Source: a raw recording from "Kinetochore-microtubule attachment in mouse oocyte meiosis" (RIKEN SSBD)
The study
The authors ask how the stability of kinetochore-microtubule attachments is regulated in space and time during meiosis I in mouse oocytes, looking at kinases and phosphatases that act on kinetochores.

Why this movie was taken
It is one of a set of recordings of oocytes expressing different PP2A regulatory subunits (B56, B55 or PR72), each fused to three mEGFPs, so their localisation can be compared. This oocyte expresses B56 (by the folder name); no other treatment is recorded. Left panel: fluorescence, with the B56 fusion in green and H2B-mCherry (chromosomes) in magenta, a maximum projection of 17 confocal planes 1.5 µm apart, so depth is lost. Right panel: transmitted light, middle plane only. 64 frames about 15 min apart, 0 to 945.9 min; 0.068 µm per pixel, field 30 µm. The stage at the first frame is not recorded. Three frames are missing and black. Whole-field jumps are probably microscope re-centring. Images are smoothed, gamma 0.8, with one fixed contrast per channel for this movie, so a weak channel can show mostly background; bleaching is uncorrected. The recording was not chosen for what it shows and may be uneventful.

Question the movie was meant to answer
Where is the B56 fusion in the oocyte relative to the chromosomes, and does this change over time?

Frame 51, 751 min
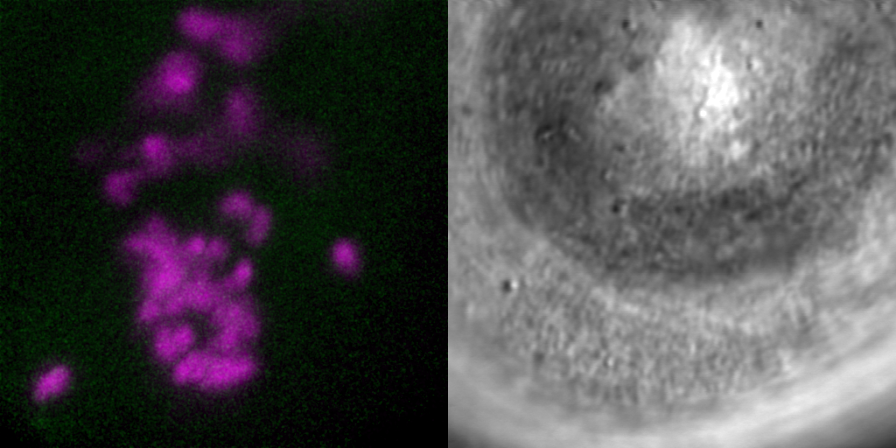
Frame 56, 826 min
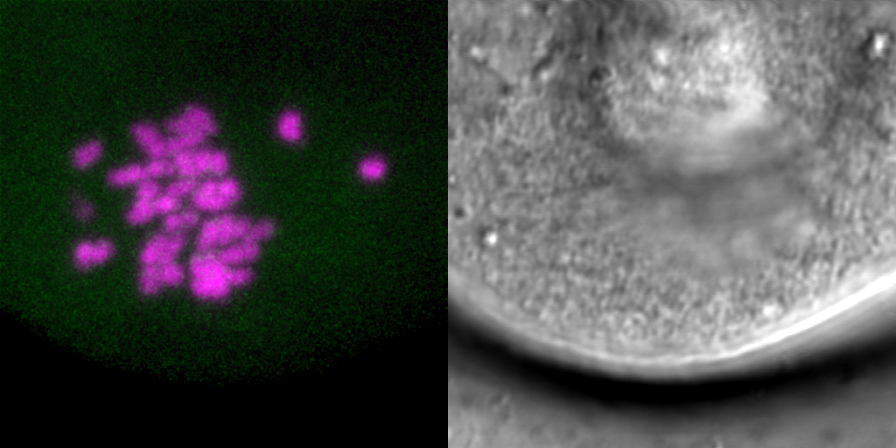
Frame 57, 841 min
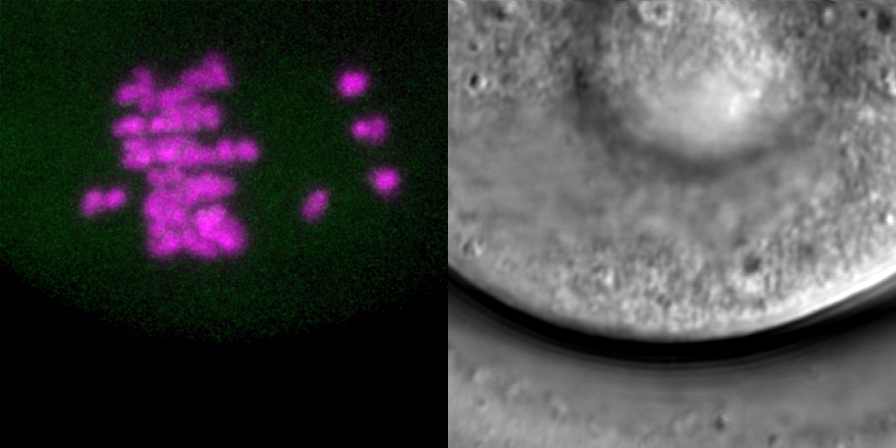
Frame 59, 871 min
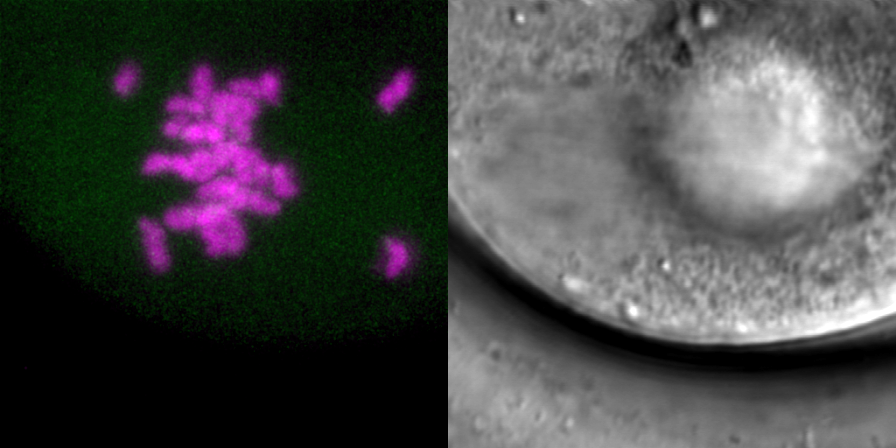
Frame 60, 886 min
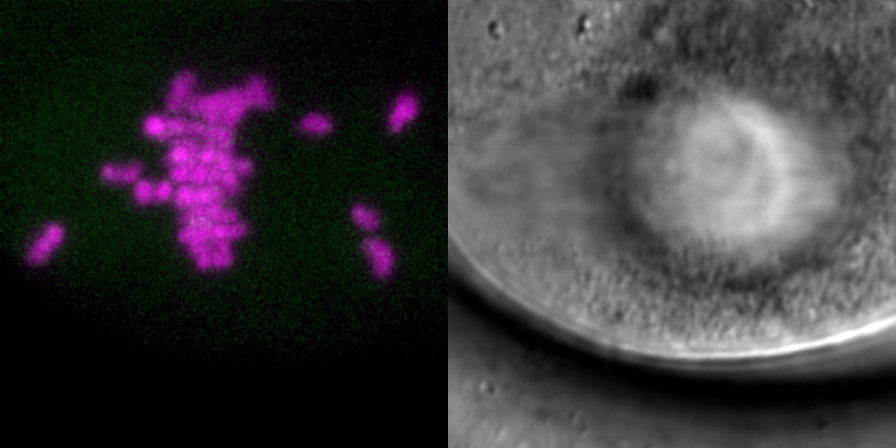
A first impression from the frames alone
B56 loads onto one daughter's chromosomes and not the other's after the same division. Seen: from about 676 min a weak B56 signal coats the group that becomes the meiosis II band and most of its flanking bodies, and it is clear from 826 min. The chromosomes nearer the midbody show none at similar H2B brightness, so channel leakage is a poor explanation. Inference: the egg and polar body differ in a factor that recruits PP2A-B56, such as CDK1 activity, Sgo2/BubR1 supply or RepoMan-type chromatin binding. The polar-body set could act as an internal control that was not designed into the experiment. Which cell each set belongs to is inferred, and imaging depth differs.

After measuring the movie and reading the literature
Egg chromosomes regain phosphatase; polar-body chromosomes mostly do not
In both of the two mouse oocytes where it could be compared, a tagged phosphatase subunit built up again on the chromosomes kept by the egg after the first meiotic division but not lastingly on most of those discarded into the polar body; why is untested.

First, what is missing. The tests that would settle this, depth-matched raw planes, a membrane marker, and BubR1, Sgo2 or Cdk1 activity in both cells, cannot be run on these movies. The contrast is seen; its cause is untested.

At the end of meiosis I one chromosome set stays in the egg and the other goes to the first polar body. In 2 of 2 oocytes where both sets are in view after loading begins, the B56 subunit of PP2A is higher on the egg's chromosomes.

In L12, at matched H2B brightness, the main set nearest the midbody is level with its cytoplasm in 7 of 7 frames (-0.8 to +0.2), and the other set is above it in 7 of 7 (+3.0 to +5.5; frames 46-52). In frame 52 brightness, sharpness and cytoplasm nearly match. The positive set becomes the meiosis II band, reaching +9 to +14, but no polar-body set is then in view.

In L22 the values are, polar body v egg, +3.5 v +12.4, +1.7 v +15.5, -0.3 v +17.3 and -0.4 v +22.0 (frames 40, 41, 42, 44). Egg loading in meiosis II occurs in 4 of 4 B56 oocytes and in none of 1 B55 oocyte. The PR72 oocyte opened does not divide and serves only as a leakage control.

Several results limit the claim. The L22 polar body is above zero in frame 40 and carries foci, so 'not sustained' is fairer than 'not loaded'. L12 bodies on the right, of unknown cell and left out of the grouped test, range from -0.5 to +3.7. Two egg-side bodies in frame 47 show none. Meiosis I chromosomes of equal brightness give up to +2.7, close to the weakest egg value; the same-frame polar-body set is the better control against leakage.

Cell identity in L12 rests on boundary radius, 11-13.6 µm v 20-35 µm, and tracking. A maximum projection could hide weak polar-body signal under other cytoplasm. It is unlikely to produce the L22 gap, but it cannot be excluded as a contributor in L12.

B56 returning to the egg is expected: recruitment depends on Cdk1 and BubR1 (source abstract), and Sgo2 leaves and returns around the same transition (PMC12436617, the nearest paper opened). The leading reading is that the egg rebuilds this docking state and the polar body does not; limited supply or early decline of the polar body would look alike. What is left as new is the same-frame contrast in two oocytes expressing a tagged subunit. The source paper's full text was not available, so it may already report it.

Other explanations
1. Limited supply of B56 or its docking proteins in the polar body, about 0.2. For: lower polar-body cytoplasm in L22 (about 6 v 12, frames 42-44), and B56 trapped in the midbody. Against: equal cytoplasm in L12, though the projection mixes the two cells there. Not tested.
2. Depth or projection masking, about 0.1 as whole cause. For: the sets lie at different depths and overlap other cytoplasm; a maximum projection can hide weak signal. Against: matched H2B, edges and cytoplasm in L12 frame 52; large side-by-side gap in L22. Needs raw planes, which are not available.
3. Dying polar body, about 0.05 (can coexist with 1). Against: GFP cytoplasm and condensed separate chromosomes in frames 46-52. No viability marker.
4. RepoMan-type arm binding, about 0.05. Against: foci and lines in L22. L12 looks diffuse, which fits it or weak blurred signal.
5. Wrong cell assignment, about 0.03. Against: boundary radius and tracking in L12; transmitted-light outline in L22. No membrane marker.
6. H2B leakage, about 0.02. For: meiosis I gives up to +2.7. Against: polar-body pixels of matched brightness give about zero; B55 and PR72 not enriched.

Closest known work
Nearest opened: PMC12436617 (passages). Same: most Sgo2, thought to recruit PP2A, leaves at meiosis I exit and is recruited again towards metaphase II, the off-then-on cycle seen here in the egg. Differs: Sgo2 rather than B56, and no polar-body comparison in the passages read.
PMC7072534 (opened, passages): review; BubR1-bound and Sgo2-bound PP2A-B56 in meiosis I; no polar-body comparison in the passages.
PMC8013787 (opened, keyword passages): mouse and yeast meiosis II deprotection; 'polar body' matched only in Methods.
PMC8967304 (abstract only): PP2A and SGO2 stained in mouse metaphase II eggs, so B56 on egg chromosomes in meiosis II is no surprise.
Left as new: only the same-frame egg v polar-body contrast, in 2 oocytes.

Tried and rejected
Leakage: unlikely given polar-body pixels and B55/PR72, though meiosis I gives up to +2.7. Wrong cell: unlikely in L12 by radius and tracking. Focus: unlikely as sole cause; projection masking cannot be removed. L11 and L13 as further same-frame tests: not usable; L11 polar-body frames 40-44 near zero or negative precede egg loading. L12 frames 53-64: polar-body set blurred or absent. Whole-mask correlations in frames 31-48 not used because the midbody overlaps. Seven literature searches gave no egg v polar-body comparison of B56; titles and abstracts only.

